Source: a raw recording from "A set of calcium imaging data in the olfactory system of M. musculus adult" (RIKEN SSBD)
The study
Two-photon GCaMP imaging in living mice of sensory neurons, their axon terminals in the olfactory bulb, and mitral/tufted cells, comparing activity during nasal airflow (natural breathing, artificial sniffing or continuous flow) and during odors at several dilutions.

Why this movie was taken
It is one trial of a series pairing guaiacol 1:1000 or acetophenone 1:100 with periodic or continuous airflow. Here it is acetophenone with continuous flow (both read from file labels); the odor itself may be pulsed. The signal is from mitral/tufted cells, inferred to be dendrites in glomeruli; GCaMP brightens when calcium rises. Both panels show the same 509 x 24 µm strip. Top: fluorescence in gray, fixed contrast. Bottom: change from the 47-52 s mean, blurred over 4 µm: black none, red +30%, yellow +80%, white +150% or more, blue -25%, cyan -50%. The detector offset was not subtracted. Frames are 0.106 s apart, each the mean of 3 scans, covering 47.0-68.8 s of a 76 s recording. Odor times are not recorded; onset near 54 s is inferred from other sampled trials. Motion and bleaching are uncorrected.

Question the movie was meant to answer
Does mitral/tufted cell calcium change during acetophenone under continuous airflow, and if so where in the strip, when, and with what time pattern?

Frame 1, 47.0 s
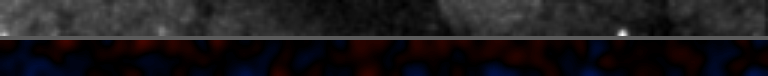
Mitral and tufted cells carry the olfactory bulb's output, and here they are probably at rest, before the inferred odor onset. Each typically sends one apical dendrite into a glomerulus, where the axons of sensory neurons sharing one odorant receptor release glutamate onto its tuft. Periglomerular and granule cells inhibit the mitral/tufted cells in turn, so an odor can raise or lower their firing. GCaMP reports the calcium that enters with spikes and synaptic input, lagging and smoothing the electrical activity.

Known work shows that many sensory neurons also respond to the mechanical force of airflow, so sniffing normally imposes a rhythm on the bulb. Continuous flow should remove most of that periodic drive, leaving acetophenone, plus circuit dynamics, to set the timing of any response.

The GCaMP-filled neuropil forms broad, brighter territories separated by dimmer gaps, probably dendritic tufts of different glomeruli with sparsely labelled tissue between them; the few small bright spots could be labelled cell bodies or thick processes. Calcium sits close to its baseline mean: small rises and dips are scattered across territories and gaps alike, as expected from noise in a single frame, and no glomerulus-sized region stands out. One frame cannot show whether a slower rhythm persists.

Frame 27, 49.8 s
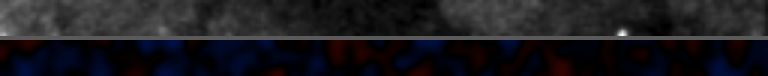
The mitral/tufted dendrites are probably not silent before the odor: the far-left tuft brightens by about 8% at 47.5 s, and near 48.0 s the large tuft beside it brightens almost uniformly by about 7%, stopping at the narrow dim border. A similar, patchier rise of about 4-6% appears beyond the wide gap at the same moment, and the tuft between the narrow border and the gap follows with about 6% at 48.2 s. By 48.4 s this pattern has broken up, and at 49.8 s only scattered small rises and dips remain.

Filling one territory to its edge is unlike pixel noise and fits shared excitation within a glomerulus, where known electrical coupling and glutamate spillover help sister mitral/tufted cells fire together. The trigger could be spontaneous input or residual airflow drive; the different timing in each territory argues against a focus shift or uniform brightness artifact. These transients do not establish a rhythm, and no sustained response has begun.

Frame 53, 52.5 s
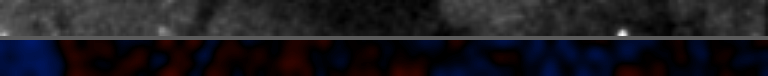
Before the inferred odor onset, different groups of mitral/tufted tufts are fluctuating separately. The large tuft brightens by about 7% at 50.5 s and is back at baseline 0.1 s later, as the tuft between the narrow border and the wide gap begins to rise, reaching about 6% at 50.7 s. Each rise lasts only a few tenths of a second, so they probably reflect short shared bursts rather than sustained drive. The second tuft then sits about 5% low from 51.4 to 52.0 s.

At 52.5 s the far-left tuft has dipped almost uniformly by about 7%, stopping at its own border while its neighbor sits slightly above baseline. This could be periglomerular inhibition or a lull in spontaneous input, because the baseline mean itself includes spontaneous bursts. Changes confined to single territories argue against a whole-field brightness shift. All of them are small, so any odor response should be easy to tell apart by size or duration.

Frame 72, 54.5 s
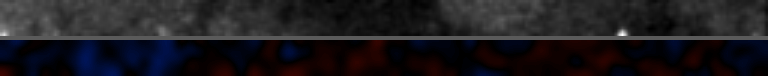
The mitral/tufted tufts are still fluctuating at rest levels, and no odor response is visible although the inferred onset near 54 s has just passed. The far-left tuft is back within a few percent of baseline almost at once, dips again by about 6% at 53.1 s and sits slightly above baseline by 53.9 s, so each lull or bout of inhibition is very short. Calcium in the tufts beyond the wide gap stays only 1-3% low from 53.6 to 54.2 s, then returns to baseline, while the large tuft beside the far-left one slips about 4% low at 54.4-54.5 s.

These small, unmatched changes suggest that the glomeruli are still following separate local input, and none shows a regular rhythm. The dips are too small and brief to call odor-evoked suppression. A response could still be on its way, since odor delivery, receptor transduction and GCaMP's rise each add delay, and the onset time itself is uncertain.

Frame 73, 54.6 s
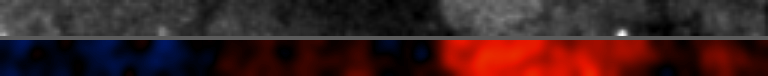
The mitral/tufted tufts just beyond the wide gap have abruptly become active, probably the start of the acetophenone response. Within one frame, about 0.1 s, their calcium goes from near baseline to about 25-30% above it, filling the bright territory bordering the gap and, slightly less strongly, the adjoining dimmer one. The rise stops sharply at the gap, and a weaker one, about 10%, appears in the tuft at the far right end.

Such a fast, shared onset fits a synchronous volley of glutamate from sensory axons, probably amplified by coupling among sister cells. It is several times larger and more extensive than the earlier bursts, but a single frame cannot show whether it will last.

The far-left and neighboring large tufts remain only 3-4% low, within their resting range, so nothing yet points to lateral inhibition from the newly active glomeruli. This uneven pattern argues against a whole-field brightness change.

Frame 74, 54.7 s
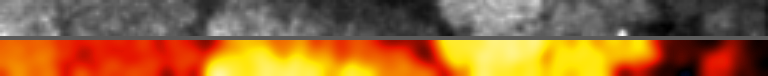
The mitral/tufted cells of nearly every glomerulus in the strip are now excited together, which strengthens the case for an acetophenone response. Within about 0.1 s, calcium beyond the wide gap climbs from 25-30% to roughly 80-100% above baseline. The tuft between the narrow border and the gap, barely raised before, reaches about +80%, while the far-left and large tufts swing from slightly low to about +50% and +35%.

The territories beyond the gap therefore led by about one frame, perhaps because their sensory axons are more sensitive to acetophenone or reach threshold sooner; they lead by one frame in the other acetophenone trial with continuous flow too. Such broad recruitment fits a fairly concentrated odor, but a pressure pulse from odor delivery could also drive mechanosensitive axons together. The earlier small dips were clearly not lasting suppression.

The far-right tissue rises least, by only about 10-25%, arguing against uniform brightening. The wide gap's rise of about 50% may come from dimly labelled dendrites or out-of-focus light from active neighbors.

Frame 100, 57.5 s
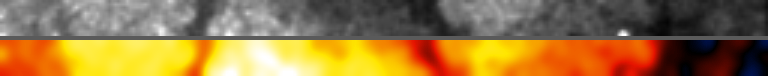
The mitral/tufted cells are responding for seconds in a train of regular surges, 0.6 s apart, with different strength in each glomerulus. Beyond the wide gap calcium peaks at about 54.9, 55.5, 56.1, 56.7 and 57.3 s. The first volley is the strongest for most: the tuft between the narrow border and the gap passes +150% by 54.9 s, and the large and far-left tufts reach nearly +150% with it. Later peaks shrink in the large tuft, to about +120%, and its troughs sink from about +65% to +35%, while the tufts beyond the gap keep peaking near +115%.

The far-left tuft changes most. Its second surge reaches only about +20%, it falls to baseline at 55.9 s beside a still-active neighbor, and from 56.2 s it gives small surges of 40-45%. Strong adaptation of its sensory input or local inhibition could do this. Far-right tissue joins once, to about +35% at 55.0 s, then gives only faint rises.

This persistence weakens a single pressure pulse and favors acetophenone input. Such regular surges are unlike the irregular resting fluctuations; their spacing equals the artificial sniff interval of the periodic-flow trials, so repeated odor pulses from the apparatus are the likeliest pacemaker.

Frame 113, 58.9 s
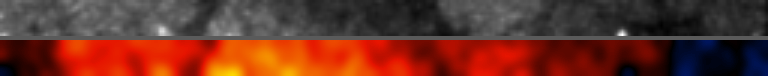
The mitral/tufted cells keep cycling between strong and weak excitation, two more surges following at the same 0.6 s spacing. Calcium in most tufts sinks near 57.7, 58.2 and 58.9 s and peaks near 57.9 and 58.5 s. The tuft between the narrow border and the wide gap swings from about +155% to roughly +50%, so its troughs stay well above rest, probably in part because GCaMP does not clear its calcium between surges.

The glomeruli do not peak together. At 58.4 s the tufts beyond the gap are near their maximum while the far-left one is still at baseline; the large tuft peaks about 0.1 s later, and the far-left one at 58.6 s, when the leaders have eased. The sequence differs from onset, when the far-left tuft rose ahead of the large one, so its later lag probably developed with its weakening response.

Such staggering, with far-right tissue near baseline, argues against simple focus movement. Under continuous flow this rhythm was absent before the odor, which argues against breathing-linked airflow drive. Its timing instead fits odor delivered in pulses, with sensory-input dynamics and inhibition shaping each glomerulus's share.

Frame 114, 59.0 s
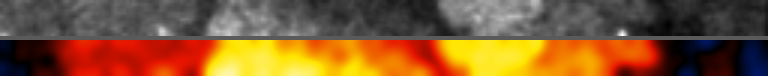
The mitral/tufted cells beyond the wide gap have just begun another surge, the eighth since onset, again ahead of the large and far-left tufts. Within about 0.1 s, calcium in the bright territory bordering the gap jumps from roughly +25% to +80%, and the adjoining dimmer one from about +15% to +55%. The tuft between the narrow border and the gap climbs with them from +50% to +90%, whereas it lagged by a frame at onset.

The large tuft stays near +30%, and the far-left one slips back to baseline. This lag has accompanied each of the recent surges, so it is a reproducible phase difference between glomeruli: roughly 0.04 s for the tuft between the border and the gap, 0.08 s for the large tuft and 0.15 s for the far-left one. In other work, glutamate input to mitral/tufted dendrites starts at consistently different times in different glomeruli [PMC8059884], so later receptor input could cause it, as could inhibition recruited by the early glomeruli.

The surge begins 0.6 s after the last. Its abruptness and punctual timing fit a fresh synchronous sensory volley from another odor pulse better than rebound from inhibition.

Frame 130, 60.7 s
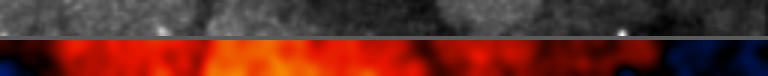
The mitral/tufted cells keep surging every 0.6 s, so the response is a sustained train rather than a brief onset burst, though it is adapting in some glomeruli. Beyond the wide gap calcium peaks at 59.1, 59.7 and 60.3 s, with the large tuft just behind, and it is low at 59.5, 60.1 and 60.7 s. The large tuft now swings between about +25% and +95-105%, roughly a third below its first peaks, and the tuft between the narrow border and the gap has also weakened, whereas the tufts beyond the gap still peak at about +110%. Glomerulus-specific adaptation like this is known for glutamate input to mitral/tufted dendrites [PMC8059884].

The phase difference holds: at 59.3 s the far-left tuft is at its small peak, about +30%, when the tufts beyond the gap and the large tuft are already falling. The tuft between the border and the gap stays near +45% or higher even in troughs, whereas the far-left one returns to baseline each time. Far-right tissue shows barely more than a trace of the rhythm.

Such clocklike spacing, within about 0.01 s beyond the gap, argues for an external pacemaker, most likely pulsed odor, over free-running breathing or recurrent inhibition.

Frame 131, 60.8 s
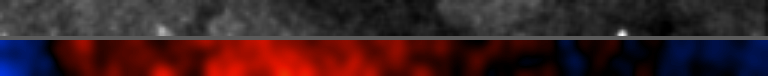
The mitral/tufted cells are losing excitation in nearly every glomerulus at once, sinking into the deepest trough since the response began. Within about 0.1 s, calcium beyond the wide gap falls from roughly +20% to near baseline, with the adjoining dimmer territory at or slightly below it. The large tuft drops to about +10%, and the far-left one from baseline to about 10% below. The tuft between the narrow border and the gap declines from about +45% to +25%.

At the 0.6 s spacing, the tufts beyond the gap should already be near the top of another surge, so its absence favors the end of odor delivery over one more cycle trough, though a delayed pulse is not excluded by one frame. The far-left tuft's fall below baseline suggests that its resting activity is reduced too, through periglomerular or granule-cell inhibition or weaker spontaneous sensory input. Far-right tissue barely changes, arguing against uniform dimming.

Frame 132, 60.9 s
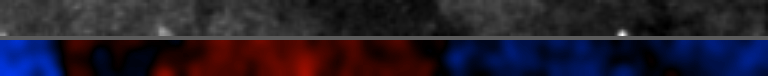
The mitral/tufted cells have now lost nearly all their acetophenone-driven excitation, and several glomeruli have dropped below rest. Calcium in the territories beyond the wide gap sinks from near baseline to about 6% below it, and the far-left tuft deepens to about 16% below. The large tuft is almost at baseline, while the tuft between the narrow border and the gap, the strongest responder, keeps only about +10%, perhaps because its calcium had further to clear.

The surge due by about 60.9 s has not come, which points to odor offset. Simple withdrawal of odor input should only return calcium to baseline; the undershoot therefore suggests that spontaneous activity is also reduced. Lingering periglomerular and granule-cell inhibition could do this, but so could a drop in resting sensory glutamate: in other work, suppressed mitral/tufted calcium nearly always came with suppressed glutamate input [PMC8059884]. Bleaching is too slow to explain a drop this fast.

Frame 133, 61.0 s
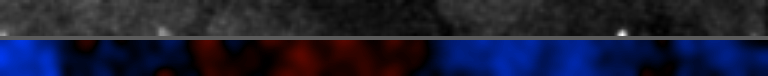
The mitral/tufted cells are sliding further into post-surge suppression, and no new surge has arrived. Calcium in the territories beyond the wide gap drops from roughly 6% to about 13% below baseline and becomes more uniformly low, including the dimmer adjoining tuft. The large tuft slips from near baseline to slightly below it. The far-left tuft moves only from about 16% to 18% below, so its fall has nearly bottomed out.

Only the tuft between the narrow border and the gap is still marginally and patchily above rest, by a few percent, as expected if GCaMP is still releasing calcium after its strongest response. The next surge is now clearly overdue, which further favors odor offset, with lingering inhibition or reduced resting sensory input holding spontaneous activity down.

Far-right tissue, which barely responded to acetophenone, is also about 8-10% low. That could be network-wide inhibition, but it weakens the earlier case against focus movement contributing to the undershoot.

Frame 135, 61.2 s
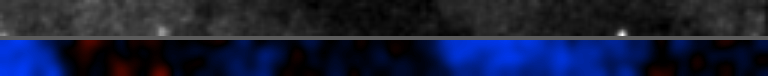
The mitral/tufted cells have lost the last of their acetophenone-driven excitation, and post-odor suppression is deepening selectively. The tuft between the narrow border and the wide gap, the strongest responder, goes from just above baseline to about 5% below within 0.2 s, as its remaining calcium clears. The territories beyond the gap sink further, to about 18% below baseline, with the dimmer one following slightly less, while the far-left tuft holds near its floor of about 20% below.

The large tuft, despite its strong surges, stays around baseline, so the depth of suppression does not simply track the size of the preceding response. That suggests inhibition, or loss of spontaneous sensory drive, that differs between glomeruli, though residual calcium could mask suppression in strong responders.

Far-right tissue recovers almost to baseline as the territories beside it deepen, which weakens the focus-movement explanation raised in the last note. With no surge since about 60.3 s, odor offset is now the likeliest reading.

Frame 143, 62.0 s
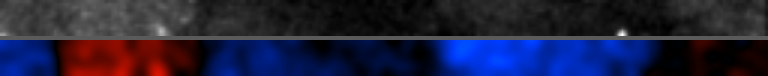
The mitral/tufted cells of the large tuft have become active again on their own, while the glomeruli that led the acetophenone response stay suppressed. The large tuft holds at baseline until about 61.6 s, then its calcium climbs over roughly 0.4 s to about 14% above, filling the territory to both borders. This slower, local rise does not look like a returning odor surge, because the tufts beyond the wide gap stay about 20% low and the former strongest responder stays 8-10% below baseline. In the other acetophenone trial with continuous flow this tuft also rises above rest by about 62 s, whereas after guaiacol it is held about 15% below. An odor-specific off-response or rebound therefore fits better than chance spontaneous bursting.

The far-left tuft meanwhile recovers from about 20% to 10% below baseline, so its suppression is lifting while that beyond the gap persists, suggesting inhibition or lost sensory drive with a different duration in each glomerulus. The large tuft never sank clearly while its calcium cleared, making masked suppression there less likely. Such opposite changes also argue against bleaching or uniform dimming.

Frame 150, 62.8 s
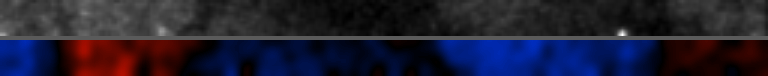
The mitral/tufted cells of the large tuft are active above rest with a fluctuating level, while suppression beyond the wide gap begins to lift slowly. The large tuft's calcium falls from about +14% to about +3-5% by 62.2 s, then climbs from 62.5 s to about +15% at 62.7 s, filling the territory once more. Because it hardly touches baseline in between, the bursts seem to ride on a modest lasting elevation, as an off-response in these cells could produce. Two peaks about 0.7 s apart do not establish a rhythm.

The territories beyond the gap ease only from about 20% to 13% below baseline and show no matching burst, so their input is still missing or their inhibition still outweighs it. The former strongest responder drifts from about 10% to 5% below, while the far-left tuft stays about 10% low. The far-right tuft hovers about 5% above rest. Fast bursts in one glomerulus beside slow recovery in others suggest local control rather than a shared optical change.

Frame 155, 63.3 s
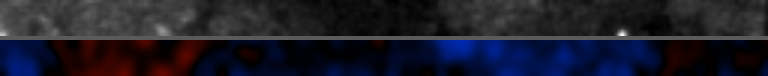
The mitral/tufted cells of the large tuft are ending their second post-odor burst, while suppression elsewhere keeps fading gradually. The tuft's calcium declines from about +11% at 62.8 s to a patchy baseline by 63.1 s, taking roughly 0.3 s, as expected when firing stops and GCaMP slowly releases calcium. It then edges back to about +5% by 63.3 s. That partial return could be a third, weaker burst, but it is barely larger than frame-to-frame noise, so a regular rhythm remains unproven.

The territories beyond the wide gap ease from about 13% to 8% below baseline, with the part bordering the gap staying lowest. The former strongest responder reaches nearly baseline, and the far-left tuft stays about 10% low. Three seconds after the last surge, this slow recovery probably reflects waning inhibition or gradually returning sensory input. The far-right tuft settles from slightly above rest to near baseline, so the recovery is not uniform brightening.

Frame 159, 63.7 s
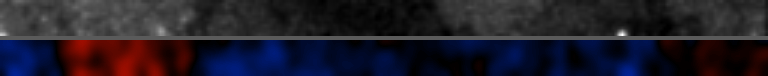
The mitral/tufted cells of the large tuft are in a third, weaker post-odor rise, so the partial return in the last note was probably real rather than noise. Their calcium holds at about +7% from 63.4 s, then reaches roughly +11% at 63.7 s, still within the same borders. This gradual build-up differs from the abrupt odor surges, and the peaks, about 0.7 s and then 1 s apart, suggest irregular bursting rather than a fixed airflow rhythm.

Across the narrow border, the former strongest responder slips from about 4% to 8% below baseline by 63.6 s. Lateral inhibition from its bursting neighbor could cause this, but so could an independent lull, and the change is near the resting fluctuation.

The territories on both sides of the edge beyond the wide gap recover together, from about 8% to 4% below baseline, so suppression there has largely lifted. The far-left tuft remains about 8-10% low, and far-right tissue rises only slightly.

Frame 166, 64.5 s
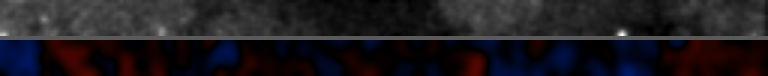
The mitral/tufted cells of the large tuft fire one more post-odor burst and then quieten, while most other glomeruli finish returning to rest. The large tuft's calcium eases to about +7% by 63.9 s, rises over about 0.2 s to +14% at 64.1 s, filling the territory to its borders, then decays to a patchy +3% by 64.5 s. Coming only about 0.4 s after the previous peak, this burst makes the intervals clearly uneven, which argues against a fixed airflow rhythm.

The former strongest responder recovers to baseline by 64.0-64.1 s, just as its neighbor peaks, which weakens the lateral inhibition suggested in the last note; an independent lull fits better. The territories beyond the wide gap linger about 5% below baseline until 64.0 s and reach it by 64.1-64.2 s, about four seconds after their last odor surge. The far-left tuft climbs to within about 1% of baseline at 64.2-64.4 s, then slips back to 5% low, so its inhibition or lack of input eases only briefly.

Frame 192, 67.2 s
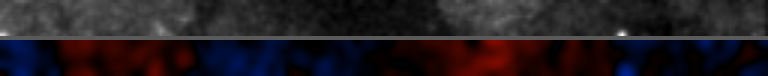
The mitral/tufted cells have settled into separate, unsynchronized activity in each glomerulus, with no new acetophenone-like surge across the strip. The large tuft stays slightly above rest and keeps bursting irregularly: about +9% at 64.6-64.8 s, +11% at 65.4 s, near baseline at 65.8 s, +16% at 66.2 s and back to +3% by 66.4 s. The rises stop at the same borders, so the quietening at 64.5 s was only a pause between bursts.

The bright territory bordering the wide gap, among the most suppressed after the odor, now slightly overshoots rest. It holds about 2-6% above from 65 s, with peaks near 9% at 66.6 and 67.2 s, when the large tuft is only modestly raised. Its spontaneous input has probably returned, or inhibition has eased past its earlier level; the same small overshoot follows acetophenone in the other continuous-flow trial, though slow focus drift could contribute.

The former strongest responder dips by about 6% at 65.8-66.2 s and again by about 5% at 67.2 s, and the far-left tuft stays mostly 5-8% low. These opposite changes fit local input and inhibition better than whole-field brightening.

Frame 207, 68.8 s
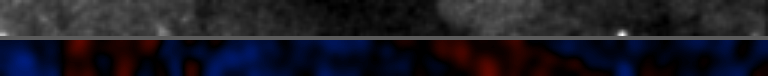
The mitral/tufted cells remain in resting-type activity, each glomerulus fluctuating on its own, and no acetophenone-like surge returns before the movie ends. The former strongest responder shows a brief rise of its own, from about 5% below baseline at 67.2 s to about 4% above at 67.5 s, while the large tuft drops just below baseline. By 67.8 s it is about 6% low again and stays there.

The large tuft builds another burst from 68.0 s, reaching about +9% at 68.6 s before falling to a patchy +2% at 68.8 s. Its neighbor stays low meanwhile, which fits lateral inhibition, but that dip was already present before the burst, so independent input remains as likely.

The territory bordering the wide gap holds about +3-6%, a steadier elevation that could be tonic input or slow drift. The far-left tuft touches rest at 68.6 s but falls back to about 7% low, so its low state outlasts the odor response by about eight seconds. It ends similarly low in the other acetophenone trials and after guaiacol, so it is not an acetophenone-specific effect; bleaching or lasting adaptation could contribute.

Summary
Mitral/tufted cells receive glutamate from sensory axons in glomeruli, while local interneurons restrain them. From 47.0 to 54.5 s, their presumed tufts fluctuated separately by only a few percent, without a regular rhythm. At 54.6 s the tufts beyond the wide gap brightened, and by 54.7 s nearly every glomerulus had joined, probably because acetophenone had arrived. The first volley was strongest: the tuft between the narrow border and the gap exceeded +150% by 54.9 s, and the large and far-left tufts nearly reached it. Ten surges followed one another exactly 0.6 s apart until 60.3 s. The far-left tuft weakened at once to surges of 30-45%, the large tuft's peaks fell by about a third, and the tufts beyond the gap barely declined. The surge due by 60.8 s did not come and calcium collapsed, probably at odor offset. The territories beyond the gap fell about 20% below baseline and recovered by about 64.2 s. The large tuft escaped suppression and rose irregularly to about +15% from 61.7 s. By 68.8 s, glomeruli were again fluctuating separately; the far-left tuft remained slightly low. Lingering inhibition or reduced resting sensory input could explain the suppression.

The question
Largely answered for where, when and pattern. Mitral/tufted calcium clearly changes: most territories are excited from 54.6 to about 60.7 s, strongest between the narrow border and the gap, while far-right tissue responds mainly to the first volley. The frames at 54.6-54.7 s show onset, 54.9 s the strong first volley, 55.5-60.3 s the regular surges, 60.7-61.0 s the collapse, and 61.2-63 s the selective suppression. The response is modulated, not steady. Its 0.6 s spacing equals the artificial sniff interval of the periodic-flow trials, the other continuous-flow trials, including those with guaiacol, show the same train, and none shows it before the odor. Pulsed odor delivery is therefore the likeliest pacemaker, ahead of breathing or recurrent inhibition. Guaiacol gives a different response map, which supports an odor effect over a pure pressure pulse, but odor times are not recorded and no odor-free control was examined. The uncorrected detector offset makes every percentage smaller than the true calcium change, especially in dim tissue.

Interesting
1. Continuous flow removes the rhythm seen before odor in the periodic trials, yet the odor response surges every 0.6 s. I am confident of the rhythm and fairly confident that the apparatus sets it. In other mice, mitral/tufted cells follow odor pulses at 2 Hz and faster [PMC9145232]. Record odor concentration and valve times, then deliver unpulsed odor under continuous flow.

2. The glomeruli surge in a fixed order: tufts beyond the gap first, the tuft between the border and the gap about 0.04 s later, the large tuft 0.08 s and the far-left one 0.15 s later, and the same lags appear in the other continuous acetophenone trial. Receptor kinetics or sensitivity, or recruited inhibition, could set them. I am confident of the order, unsure of the cause. Test with faster imaging across concentrations, alongside sensory-axon imaging, where glutamate latencies also differ between glomeruli [PMC8059884].

3. Suppression after the odor does not track response size. The large tuft rises after acetophenone in both continuous trials but sinks about 15% after guaiacol, while the tufts beyond the gap are suppressed after both. This suggests an odor-specific after-response from glomerulus-specific inhibition or changed sensory input. I am confident of the difference, unsure of its cause. Test with blank trials, glutamate imaging and local GABA-receptor block.

